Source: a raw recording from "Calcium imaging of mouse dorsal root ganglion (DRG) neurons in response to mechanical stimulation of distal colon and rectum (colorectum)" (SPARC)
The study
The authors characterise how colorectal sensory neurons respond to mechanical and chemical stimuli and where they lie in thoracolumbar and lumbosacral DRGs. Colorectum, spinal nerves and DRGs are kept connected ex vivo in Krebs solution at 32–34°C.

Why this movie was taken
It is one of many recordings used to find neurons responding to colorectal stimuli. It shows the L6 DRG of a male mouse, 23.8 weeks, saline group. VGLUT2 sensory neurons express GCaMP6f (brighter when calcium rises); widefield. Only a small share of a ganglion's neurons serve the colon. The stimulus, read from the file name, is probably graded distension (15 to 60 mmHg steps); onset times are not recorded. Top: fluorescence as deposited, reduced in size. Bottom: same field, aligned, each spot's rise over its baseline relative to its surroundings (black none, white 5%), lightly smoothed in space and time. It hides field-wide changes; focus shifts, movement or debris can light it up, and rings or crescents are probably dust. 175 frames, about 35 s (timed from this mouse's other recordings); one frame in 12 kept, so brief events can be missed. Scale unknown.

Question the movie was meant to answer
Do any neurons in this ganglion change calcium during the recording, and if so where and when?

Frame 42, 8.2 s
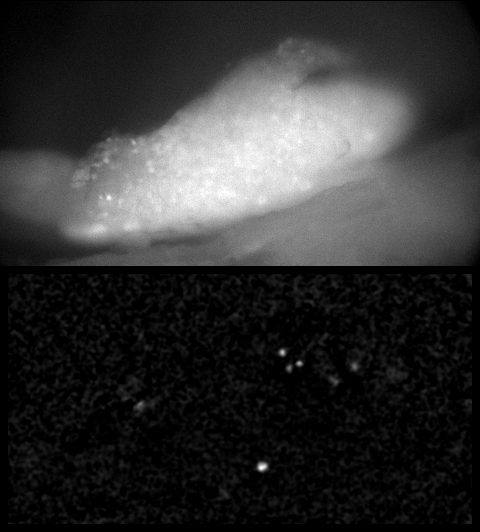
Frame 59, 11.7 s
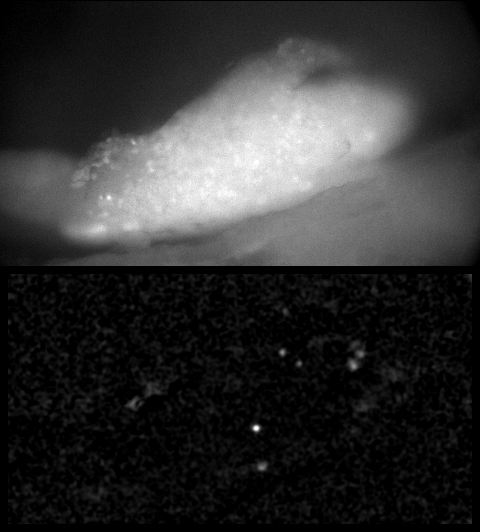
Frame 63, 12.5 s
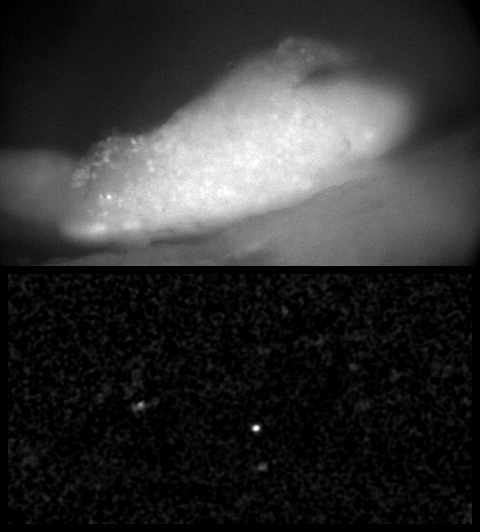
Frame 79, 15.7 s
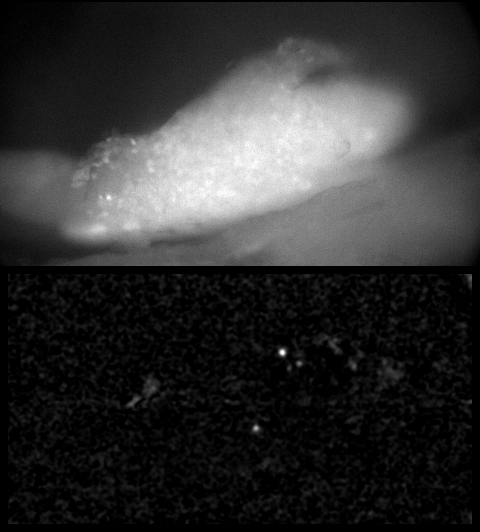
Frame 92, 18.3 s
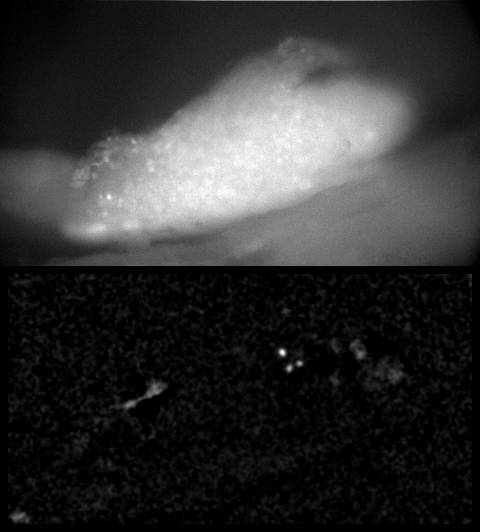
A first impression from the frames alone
Adjacent fold neurons drift in opposite directions across the four bouts: one fires later each time, its neighbour earlier and for longer. Seen: the upper soma starts with bouts 1 and 2 (about 7.4 and 14.1 s), about 1.3 s late in bout 3 (strong by 21.5-21.7 s), and gives only a faint flicker before a real burst about 4 s into bout 4 (30.6-30.8 s). The lower soma is brief and faint in bout 1, builds only late in bout 2 (17.3-18.3 s), leads bout 3 (20.3-20.5 s) and stays strong through most of bout 4. The right-hand cell weakens from bout 1 to bout 3 and returns late in bout 4. Established: gut afferents differ in threshold, adaptation and saturation. Inference: if bouts are rising pressure steps, the group may hand coding from adapting low-threshold cells to sensitising or higher-threshold cells, so latency and membership, not only amplitude, would carry pressure. Simple threshold recruitment does not predict the growing delay of an early responder. Four bouts in one recording cannot exclude independent bursting.

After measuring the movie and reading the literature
Gut neurons' opposite timing drift does not repeat
In one mouse ganglion wired to the colon, neighbouring nerve cells change how strongly they answer four bouts of what is probably rising stretch, but the claimed opposite drift in timing appears in none of three further recordings; one cell answered the last bout less than half as strongly as its best earlier bout in three of four recordings.

First, what could not be tested: no pressure log, reversed order or constant-step recording exists, so stimulus strength, order and adaptation cannot be separated. The tests that could be run went against the proposed latency code.

The source protocol gives distension as 5-second steps of 15, 30, 45 and 60 mmHg. Here tissue movement marks four bouts starting near 7.0, 13.7, 20.0 and 26.7 s, and somata beside the fold brighten with them.

The reader proposed that one cell fires later with each bout and its neighbour earlier. The upper cell reached half-peak after 1.2, 0.8, 1.4 and 4.0 s, which is one odd bout in four; steady growth appears in 5% of redraws of the bout starts. The lower cell was prompt in all four bouts; its size changed instead, from 1.3 to 8.9 and then 6.3%. The right-hand cell is two neurons, one declining and one joining only in bout 4. None of three further distension recordings of this ganglion shows the drift. The upper cell's bout-4 gap is real in this recording, but unique to it and unexplained.

One modest pattern recurs. R1's last response was below half its best earlier one in three of four recordings, with neighbouring cells masked. Only in Lyr1_3 did it hold through step 3 first; in the main movie and Lyr2_2 it had already fallen by step 3, as simple adaptation would predict. Lyr1_2 goes the other way, with 20 of 21 step-locked cells largest at step 4. Counting all early responders, 10 of 30 cell-recordings in this ganglion decline this way, with some doubtful spots, and 0 of 9 in another mouse. An apparent shared recovery of two declining cells did not repeat and is withdrawn.

Could processing make this? Traces come from top-panel fluorescence, not the contrast display, with ring and masking controls. Merging of R1 and R2 in the display did mislead the first reader. Keeping one frame in 12 (about 0.2 s apart) and 8-bit depth limit onsets to a few tenths of a second, and brief spikes are lost, but cannot create multi-second bouts or a 3-second gap. Focus planes differ between recordings, so sizes are not strictly comparable.

The nearest opened paper, PMC6513768, sorts colorectal neurons by threshold; the text read there and in PMC7991386 describes neither latency drift nor top-step decline. Bladder work describes plateauing units and an occasional class inhibited by noxious stimuli. What is left is a graded-threshold mixture with one repeatedly declining cell: ordinary, with a small lead.

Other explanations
1. Latency handover code (first reader). For: U is about 4 s late to half-peak in bout 4, and late in its main rise in bout 3. Against: not progressive, L prompt in 4 of 4 bouts, 0 of 3 repeats. About 5%.

2. Focus or movement. For: shifts at step edges; sharpness falls from 27 to 31.4 s. Against: neighbours behave oppositely at once; U bursts during constant blur; silent spots vary by a median 1.5%, R1 by 6.4% in Lyr1_3 step 4. It may still add edge spots to the decliner count (main 360,87 and 354,100). About 5% for the fold cells.

3. Bleed-through or baseline choice. True for the right-hand cell, where R1 and R2 were merged. Rejected for U by masked rings and raw intensity, and for R1's decline by masking.

4. Adaptation or fatigue over successive steps. For: R1 falls by step 3 in 2 of 4 recordings. Against: in Lyr1_3 R1 holds through step 3. Order and probable pressure always go together, so this cannot be separated. About 40% as the main reason for R1's decline.

5. Independent bursting. For: cells 'low', S, B and G fire off the bouts, and U's late burst occurs once in four recordings. Against, for the group: repeated alignment to tissue movement; U and R1 silent in shear. About 5% for the group; it may well explain U's burst.

6. Colonic contractions, or pressure that differed from nominal. For: Lyr1_2 is so different. No pressure or gut video. Not testable.

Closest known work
PMC6513768 (opened in passages), the nearest: same preparation and sensor, 791 colorectal neurons, 15-60 mmHg in 5-s steps, sorted by threshold. Same: low- and high-threshold cells in L6. Different: no latency drift or top-step decline in the parts read; Figure 3B's caption concerns distension responses.

PMC7991386 (opened in passages): the source paper, same classification, same gap.

PMC13254814 (opened in passages; preprint, mouse bladder): units whose firing plateaus with pressure, and an occasional constitutively firing class inhibited by noxious stimuli. Same: units that do not simply increase. Different: organ, nerve recording, and R1 is quiet at rest before being driven.

PMC3791392: search result only, not opened.

Left as new: at most one cell's declining response in 3 of 4 recordings of one ganglion.

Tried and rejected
Progressive latency drift: rejected. One right-hand cell: rejected, two somata. Focus, ring and bleed as causes of U's gap: not supported.

Shared R1-C350 recovery (r = 0.77): withdrawn. Its control used silent tissue; 0.77 equals the 99th percentile of 190 active-cell pairs, and the value does not repeat across steps. C350 was also already active before step 1 (pre-step SD 1.75% in Lyr1_3), so it failed the step-locked criterion and is not counted.

First decliner count from the display panel was replaced by the ratio-based count, whose detection missed R1 in Lyr2_2 and includes an off-bout cell (main 256,162) and two edge spots; it is a rough count.

Nine searches (34 include the literature checks) found no match in titles or openings; older single-fibre papers outside the open archive were not checked.

